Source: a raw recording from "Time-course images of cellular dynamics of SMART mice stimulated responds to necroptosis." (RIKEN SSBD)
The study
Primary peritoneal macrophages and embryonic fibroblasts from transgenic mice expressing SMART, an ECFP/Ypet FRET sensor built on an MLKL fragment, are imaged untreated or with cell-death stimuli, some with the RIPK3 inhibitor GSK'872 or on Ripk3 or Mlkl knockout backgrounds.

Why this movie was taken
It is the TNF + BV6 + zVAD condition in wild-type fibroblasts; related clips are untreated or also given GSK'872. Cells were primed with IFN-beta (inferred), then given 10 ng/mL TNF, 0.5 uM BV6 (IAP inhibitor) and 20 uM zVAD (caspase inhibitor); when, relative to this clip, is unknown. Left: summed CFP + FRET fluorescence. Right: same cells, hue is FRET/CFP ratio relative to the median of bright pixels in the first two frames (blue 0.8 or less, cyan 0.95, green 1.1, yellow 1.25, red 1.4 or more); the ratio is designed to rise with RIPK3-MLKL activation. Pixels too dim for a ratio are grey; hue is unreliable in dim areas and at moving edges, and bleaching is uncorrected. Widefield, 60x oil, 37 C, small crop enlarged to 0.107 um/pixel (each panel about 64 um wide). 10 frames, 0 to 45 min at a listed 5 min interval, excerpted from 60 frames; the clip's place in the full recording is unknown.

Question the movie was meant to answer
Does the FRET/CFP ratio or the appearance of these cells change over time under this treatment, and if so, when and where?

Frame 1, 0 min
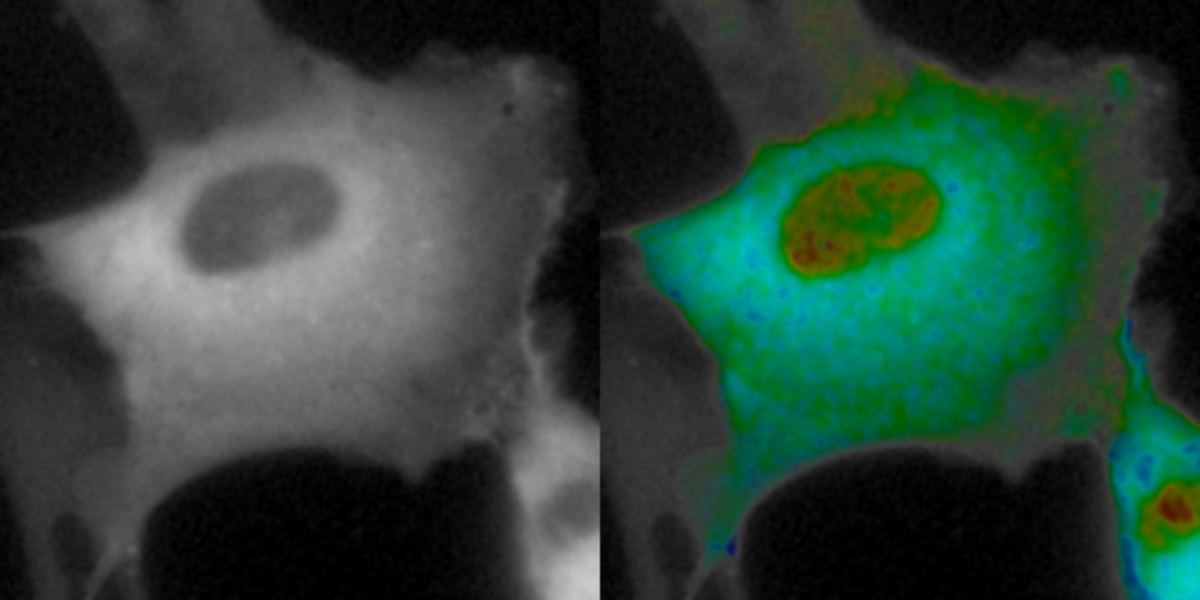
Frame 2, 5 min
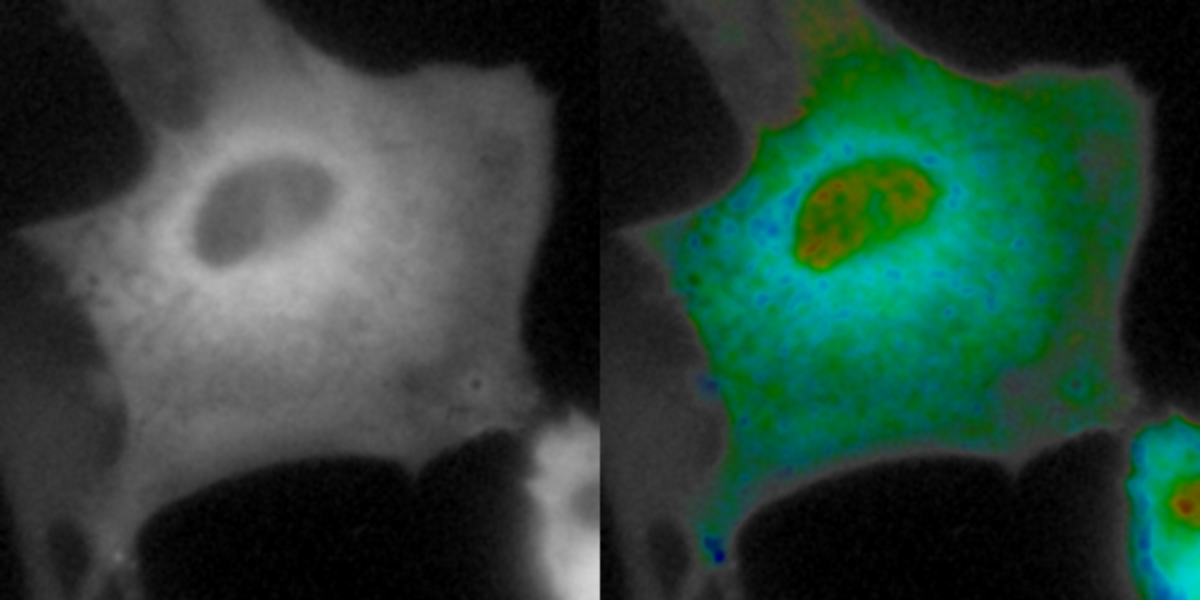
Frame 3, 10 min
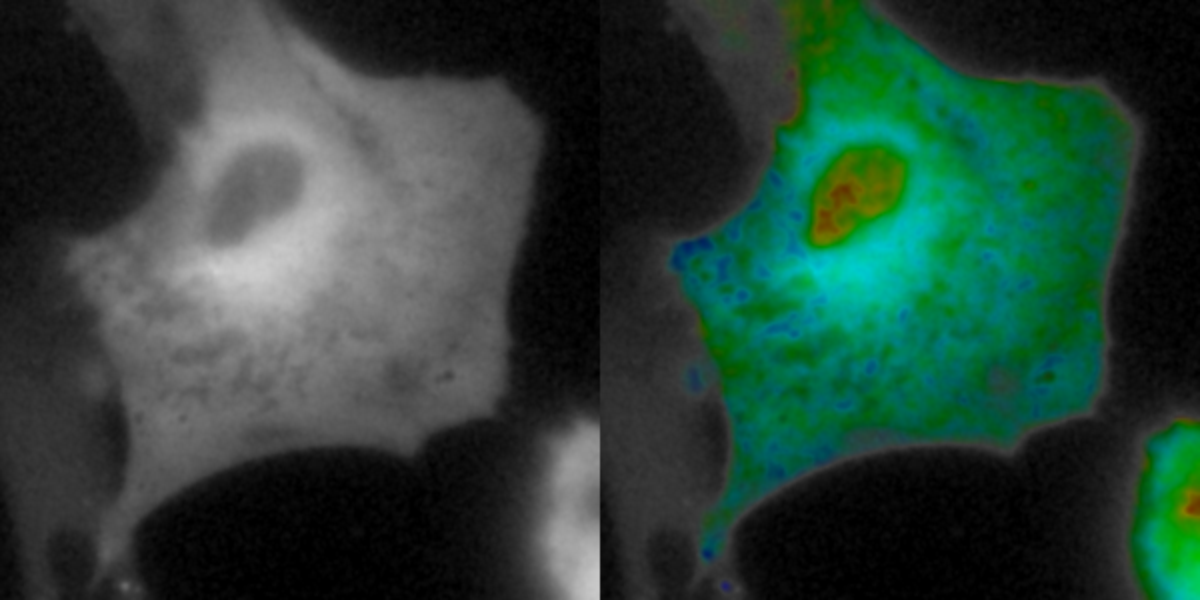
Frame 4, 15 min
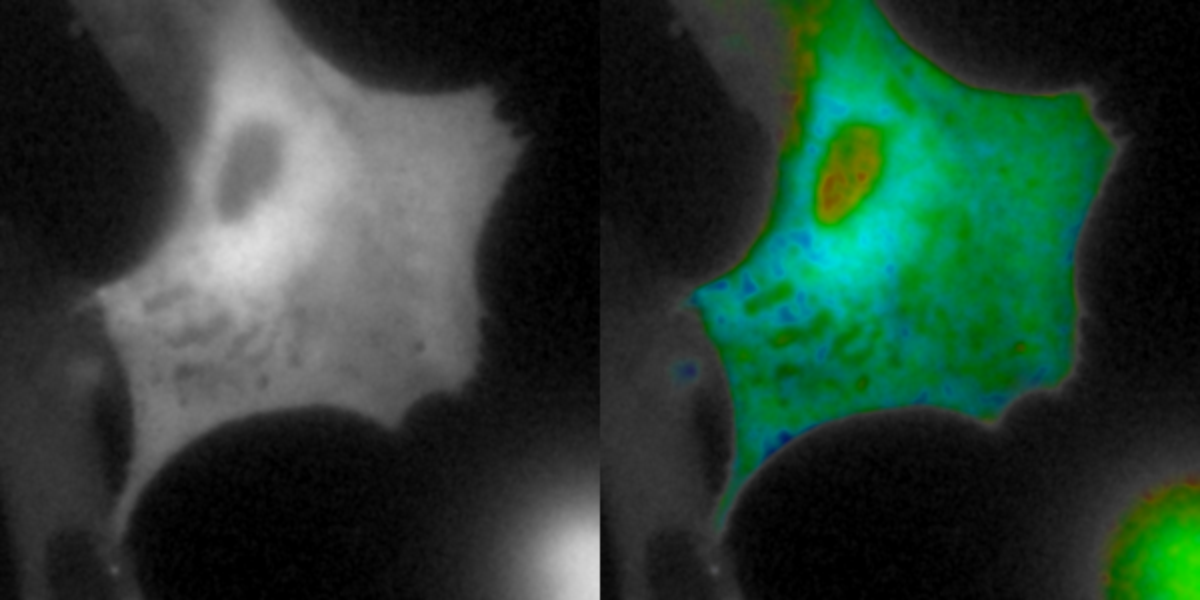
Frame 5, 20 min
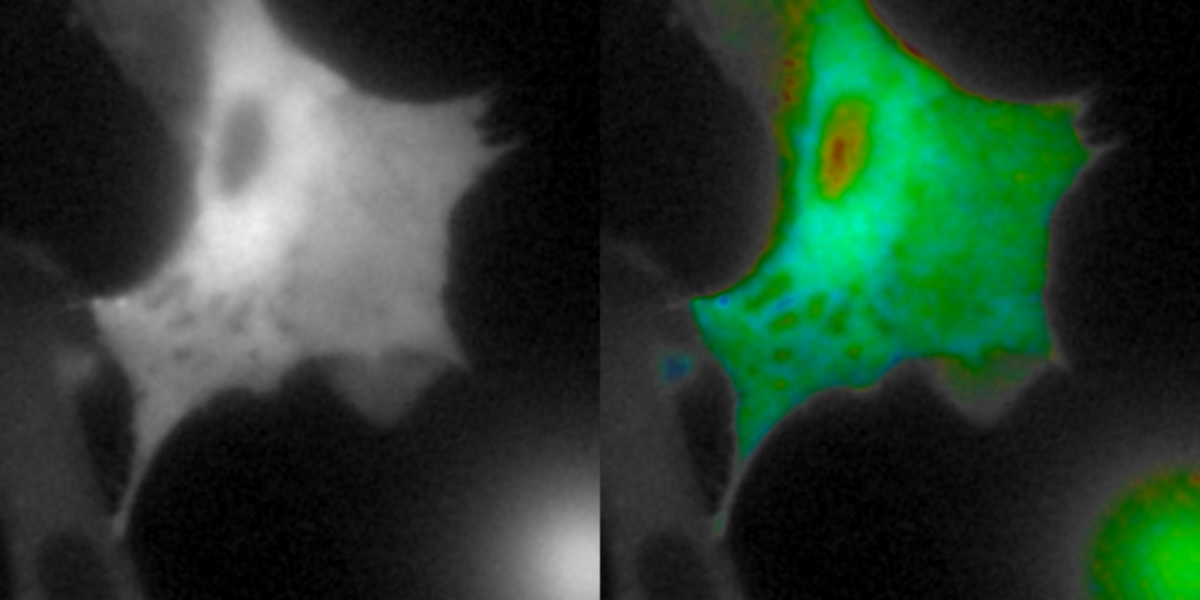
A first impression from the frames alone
The nucleus shrinks severalfold before the cell rounds up and before the ratio rises. Seen: the sensor-poor nucleus goes from a broad oval to a narrow, turned ellipse, from about 150 to 40 um2 in projection by 20 min (earlier notes), while the cell is still partly spread. It keeps a distinct boundary and stays sensor-poor. Much of the loss has happened by 10 min, before the broad cytoplasmic ratio rise at 20 min. Inference: keeping volume constant would need the nucleus to become nearly four times taller in a still-attached cell, so some real volume loss is likely. Early water loss or nuclear condensation would be the opposite of the swelling usually expected before necroptotic rupture. Relaxed flattening tension, tilting, and bright cytoplasm overlapping the edge could account for part of it.

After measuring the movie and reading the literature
Dying cell's nuclear outline shrinks as cell retracts
In the one measurable fibroblast given a necroptosis-inducing mix, the outline of the nucleus seen from above shrank to about a quarter in 20 minutes, mostly before the death sensor rose, but a flat two-dimensional view cannot tell whether the nucleus lost volume or only became rounder and taller as the cell pulled in.

Volume was not tested: this is one widefield plane, excerpted, smoothed and cropped, and the claim rests on one cell. A two-dimensional projection could by itself produce much of the shrinkage. The needed control, a living non-mitotic cell retracting equally, is not in the dataset.

What is seen is solid. The nucleus appears as a shadow because the sensor is mostly kept out of it. Its outline falls from 147 to 40 um2 in 20 minutes, losing length and width and turning about 60 degrees. Two methods agree closely to 15 minutes. Untreated outlines, in two crops probably showing one cell, creep upward by 5-18%, but that cell does not retract.

The order of events holds for this cell. Nearly half the area is gone by 10 minutes and two thirds by 15, while the whole-cell ratio stays within about 2% of its start; it is 1.04 at 20 minutes and 1.10 at 25. The cell is already changing, however: margins shift from 5 minutes and cytoplasm beside the nucleus brightens, as expected if it thickens. Shrinkage accompanies retraction and precedes only the frank rounding at 35 minutes.

The cause is unsettled. With GSK'872, the one measurable cell retracts, rounds and divides; its outline falls from 100 to 43 um2 over 15 minutes without a ratio rise. Retraction without necroptosis can thus give a smaller version of the picture. That cell is entering mitosis, its nucleus had just been larger than usual, and its envelope may be opening, so the match is imperfect.

Optical modelling cuts both ways. A nucleus growing taller at constant volume gives nearly the measured outlines, and halving the volume changes them little, so projected area cannot show volume loss. The missing sensor signal is less kind to pure rounding: in the second run half volume fits the observed fall to 0.50 and 0.40 better than constant volume does, whereas the first run, with a local reference and strong blur, lets constant volume fit. The rise in shadow brightness goes the other way, exceeding the half-volume model. Heights and blur are assumed. I put rounding plus projection bias at about 0.6 as the main cause, with partial volume loss at about 0.3.

The nearest paper opened, PMC8730821, describes nuclear rounding in rounding cells and flattening at constant volume in spreading cells. The source paper, PMC9722793, reports the ratio rise and its loss with GSK'872, without nuclear size in the passages read. What remains new is a single timed example in a cell treated to induce necroptosis. Confocal stacks of dying and equally retracted living cells would decide.

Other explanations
Real partial nuclear volume loss (water loss or condensation) together with rounding: about 0.3. For: model deficit fit above; fall in both axes. Against: deficit also falls 36.3, 32.7, 20.1, 7.9 in the dividing GSK'872 cell, though sensor entry at mitosis could explain that; observed nucleus/ring rise (+0.09, +0.13) exceeds the half-volume model (-0.02 to +0.09).
Tilt or squeezing as the left edge moves in: contributor, about 0.3 as a substantial part (overlaps with others). For: rotation of about 60 degrees and ending near that edge. Against: both axes shrink.
Sensor entering the nucleus: about 0.15 as a major cause of the lost deficit; it would not by itself move a half-depth outline inward. For: nucleus/ring 0.49 to 0.62. Against: distinct boundary to frame 5, nuclear ratio stays about 1.2.
Mitotic entry instead of necroptosis: about 0.1. For: retraction resembles the GSK'872 cell. Against: ratio rises to 1.10 by frame 6, not so in that cell before rounding; no division seen.
Segmentation, drift or saturation alone: under 0.03 (two methods, no saturation, edge width steady near 2 um in frames 1-5). Edge width does not discriminate volume: model edge ratios overlap 1 for constant and 0.75 volume.

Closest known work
Nearest opened: PMC8730821, a review of nuclear shaping. Same: nuclei round when cells round or are trypsinised; flattening in spreading occurs at constant volume; nuclear and cell volume are osmotically coupled. Differs: living spreading or detaching cells. What is left as new is one example in a cell treated to induce necroptosis, with its timing relative to the SMART ratio.
PMC9722793 (opened in part): source; reports the ratio, not nuclear size in passages read.
PMC6203740 (keyword pass): original SMART sensor; only reference-list text returned, so its nuclear morphology is untested.
PMC5752838 (keyword passages): cell-death membrane changes; shrinkage passages concern apoptosis.
PMC8508646 (two passages): nuclear collapse in apoptosis.
PMC9359995 (not opened; abstract opening): chromatin compaction before caspase-3 activation and nuclear shrinkage in apoptotic neurons.

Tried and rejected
Integrated sensor deficit as a volume measure: inconclusive. It favours some volume loss in one model run, fits constant volume in strong blur with a local reference, and collapses in the dividing GSK'872 cell. The models are mine, with assumed heights, slab-shaped cytoplasm and blur; their starting contrast (0.59-0.67) is weaker than the observed 0.49. Edge width as a test of blur: not discriminating. In-movie neighbours as controls: not measurable. First GSK'872 segmentations failed at several frames and were redone with a filled cell mask. GSK'872 whole-cell ratios at frames 25-27 discarded: mask took background, frames saturate. Frame 6 area and later frames not used. My first draft called the interpretation unsupported and gave rounding 0.75; a check went against that, so both were softened.

